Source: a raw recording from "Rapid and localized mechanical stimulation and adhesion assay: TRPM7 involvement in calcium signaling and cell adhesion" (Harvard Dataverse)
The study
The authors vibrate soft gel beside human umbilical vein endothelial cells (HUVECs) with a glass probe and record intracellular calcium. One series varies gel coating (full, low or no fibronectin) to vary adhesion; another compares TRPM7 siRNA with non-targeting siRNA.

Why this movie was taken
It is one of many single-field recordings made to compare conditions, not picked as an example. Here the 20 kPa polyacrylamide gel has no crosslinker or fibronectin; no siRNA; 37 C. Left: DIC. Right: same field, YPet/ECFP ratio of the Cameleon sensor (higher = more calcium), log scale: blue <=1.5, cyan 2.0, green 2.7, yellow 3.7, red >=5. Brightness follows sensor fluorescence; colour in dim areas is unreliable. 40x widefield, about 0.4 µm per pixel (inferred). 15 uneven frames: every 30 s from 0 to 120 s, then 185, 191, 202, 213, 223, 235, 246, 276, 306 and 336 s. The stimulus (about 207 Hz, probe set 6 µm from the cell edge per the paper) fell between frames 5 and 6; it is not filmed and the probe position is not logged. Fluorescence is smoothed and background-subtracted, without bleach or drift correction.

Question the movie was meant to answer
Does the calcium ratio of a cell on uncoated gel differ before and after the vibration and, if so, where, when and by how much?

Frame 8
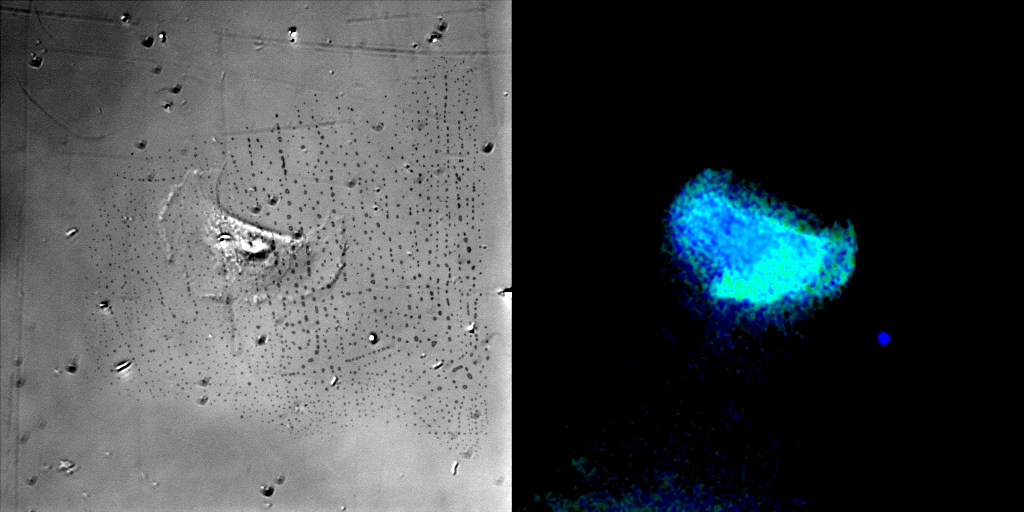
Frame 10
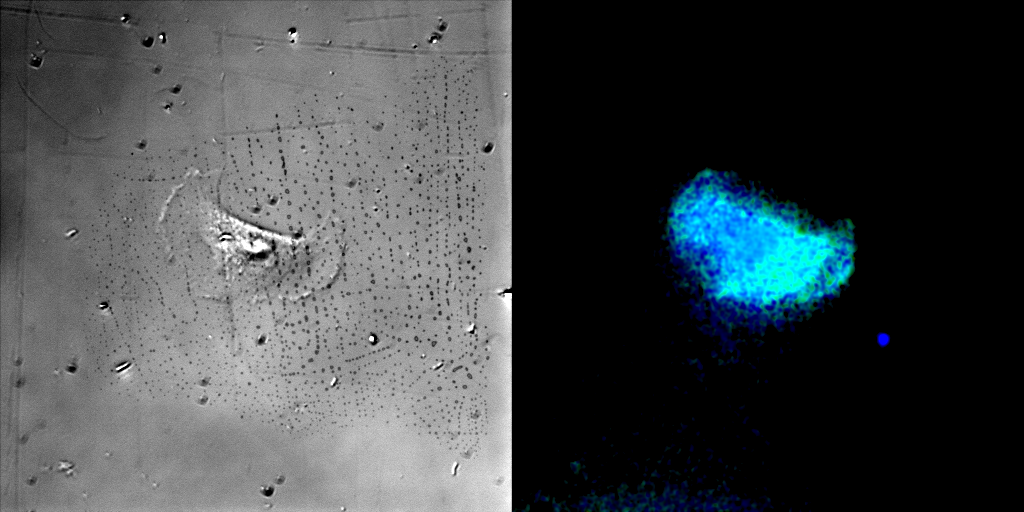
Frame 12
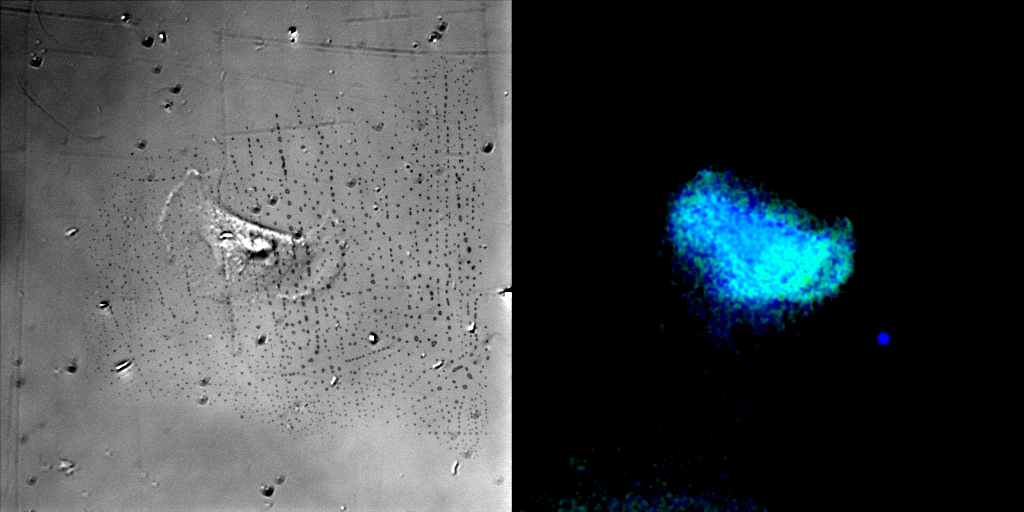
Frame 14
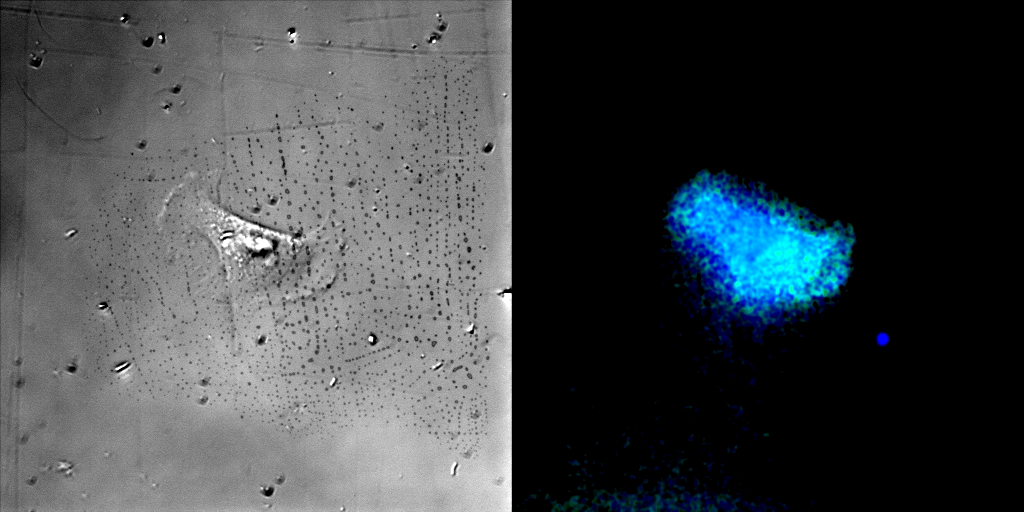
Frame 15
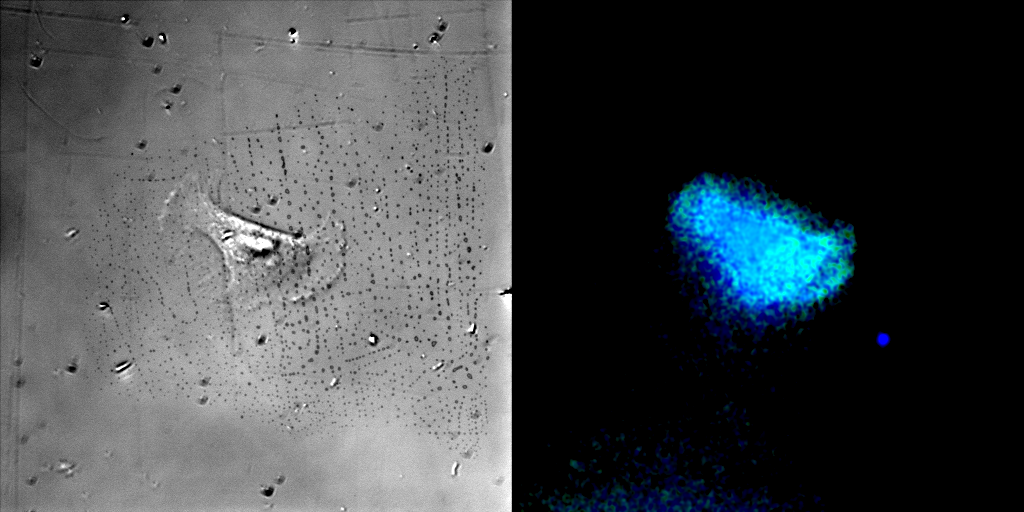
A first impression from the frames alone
The late retraction occurs beside the calcium patch, where calcium had barely risen. Seen: the strongest calcium rise (frames 6 to 9) fills the lower convex side and ends at a corner on the side toward the upper lobe. The new inward-curving margin of frames 10 to 15 forms mainly beyond that corner, while the lamella under the patch and the far lobe largely keep their places after the first pull-back. It also deepens when the ratio is nearly back to rest. Inference: local calcium-driven contraction does not simply predict this. The first loss of grip may have shifted contractile load to neighbouring contacts, which then peeled one after another, or the patch region may have been better anchored. This sharpens the notes, which place retraction on the responding side in general.

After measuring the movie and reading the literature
Cell edge peels within and beside calcium spot
In one weakly attached vessel-lining cell, the edge that curled inward after the gel was shaken covered one end of the calcium spot and a larger neighbouring area where calcium had risen little, so the two maps are only partly separate and the cause is not established.

A HUVEC on uncoated gel grips weakly. Between the last frame before the vibration and the first after it, its lower edge jumped inward by 10-14 pixels, and lamella just inside that edge showed the strongest calcium rise, 1.27 times rest. Over the next 150 s the left lamella thinned and drew back into an inward arc, while the upper lobe and right lamella largely held. Drift and bleaching do not explain this.

The first reader put this loss beside the calcium patch. That is only partly so. About two thirds of the lost area, its upper and outer parts, had no strong calcium rise (5-8%), and most of the patch stayed in place. But the other third is the patch's left end, so the lost area as a whole contains more than twice the share of strongly responding pixels found in the rest of the cell (21% against 8.7%). A mask from fluorescence loss gives the opposite balance (6.0% against 10.6%). Neither tiles nor rim sectors show a significant relation in either direction. Nor is the loss only late: it begins in the first interval after the stimulus, while calcium is raised, and continues as calcium returns to rest. Dim lamella may hide part of the rise.

The offset recurred in none of five other movies. The one other uncoated cell with a local patch lost lamella where calcium rose most (rho -0.86), although its low-calcium lobe came off last. Two of two cells without a clear calcium rise still moved an edge by eye, and one low-fibronectin cell with a 2.3-fold rise withdrew little. A brief rise in the unfilmed gap could have been missed.

The account I favour, at about 50%, is mechanical: weak contacts fail and a tensed lamella recoils between better-held parts. An inward arc is the known shape for such tension (PMC8391736). That load shifted sideways, that the patch was better anchored, or that calcium had no part is untested: there is no adhesion or traction image, probe position, calcium block or unstimulated control. Calcium-driven contraction starting at the patch remains a real rival at about 25%.

In the parts read, the source paper reports calcium amplitude and population detachment, not edge retraction. The nearest paper opened, PMC3203865 from the same lab, scores local calcium in the same way. What remains new is one cell's partly mismatched maps: a caution rather than a mechanism.

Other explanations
1. Calcium-driven contraction or adhesion release begins at the patch and acts on it and its neighbour (about 25%). FOR: first jump under the patch, loss begins while calcium is raised, lost area enriched in hot pixels; C1 rho -0.86; contraction spreads force along stress fibres (PMC5477492). AGAINST: two thirds of the lost area has no hot pixels and most of the patch stays; non-responders move edges.
2. Calcium also rose in the lost lamella but is under-read in dim pixels or missed in the 65 s gap (about 10%). FOR: brightness-matched pixels read nearly alike. AGAINST: the upper lost part is bright (smoothed signal 224) yet rises only 1.054.
3. Spontaneous retraction of a poorly attached cell (about 13%). FOR: slow lower-left margin drift before the stimulus (angle 140 kymograph); concave edge at rest; no unstimulated control. AGAINST: jump and change of slope across the stimulus.
4. Drift, bleaching or focus artefact (<2%): checks.

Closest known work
Nearest, PMC3203865 (opened, keyword passages): same lab and method, HUVECs on fully coated gel; calcium scored local, global or none; ML-7 and cytochalasin D reduce global responses. Same: local rise after gel vibration. Differs: no retraction in the passages read. 
PMC8391736 (opened, keyword passages): inward arcs between adhesion sites from line and surface tension. Same: arc shape. Differs: U2OS on micropatterns, no calcium or stimulus. 
PMC5477492 (opened, keyword passages): local RhoA activation raises traction that spreads. Same: remote effect of a local event. Differs: no edge peeling. 
PMC4421034 (opened, keyword passages): review; local calcium drives MLCK contraction and calpain-mediated detachment; predicts coincidence, as in C1. 
PMC6685976 (not opened, abstract only): traction evokes Piezo1 calcium flickers. 
Left as new: only the side-by-side map in one cell of an edge loss that extends past a local calcium patch.

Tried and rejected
My first draft called the loss 'mostly beside' the patch from the signal-loss mask (6.0% vs 10.6% hot); the DIC outline gives enrichment (21% vs 8.7%), so that wording is withdrawn. Circular-shift test on rim sectors: no significant coincidence or separation. Some automatic ridge traces hopped between gel marks (x 235 and 255; arc trace) and are unused after the first jump. NORMAL C1 tile rho -0.75 is not read as retraction. The polygon is hand-drawn; its 13-50% overlap range reflects 8 px outline error.

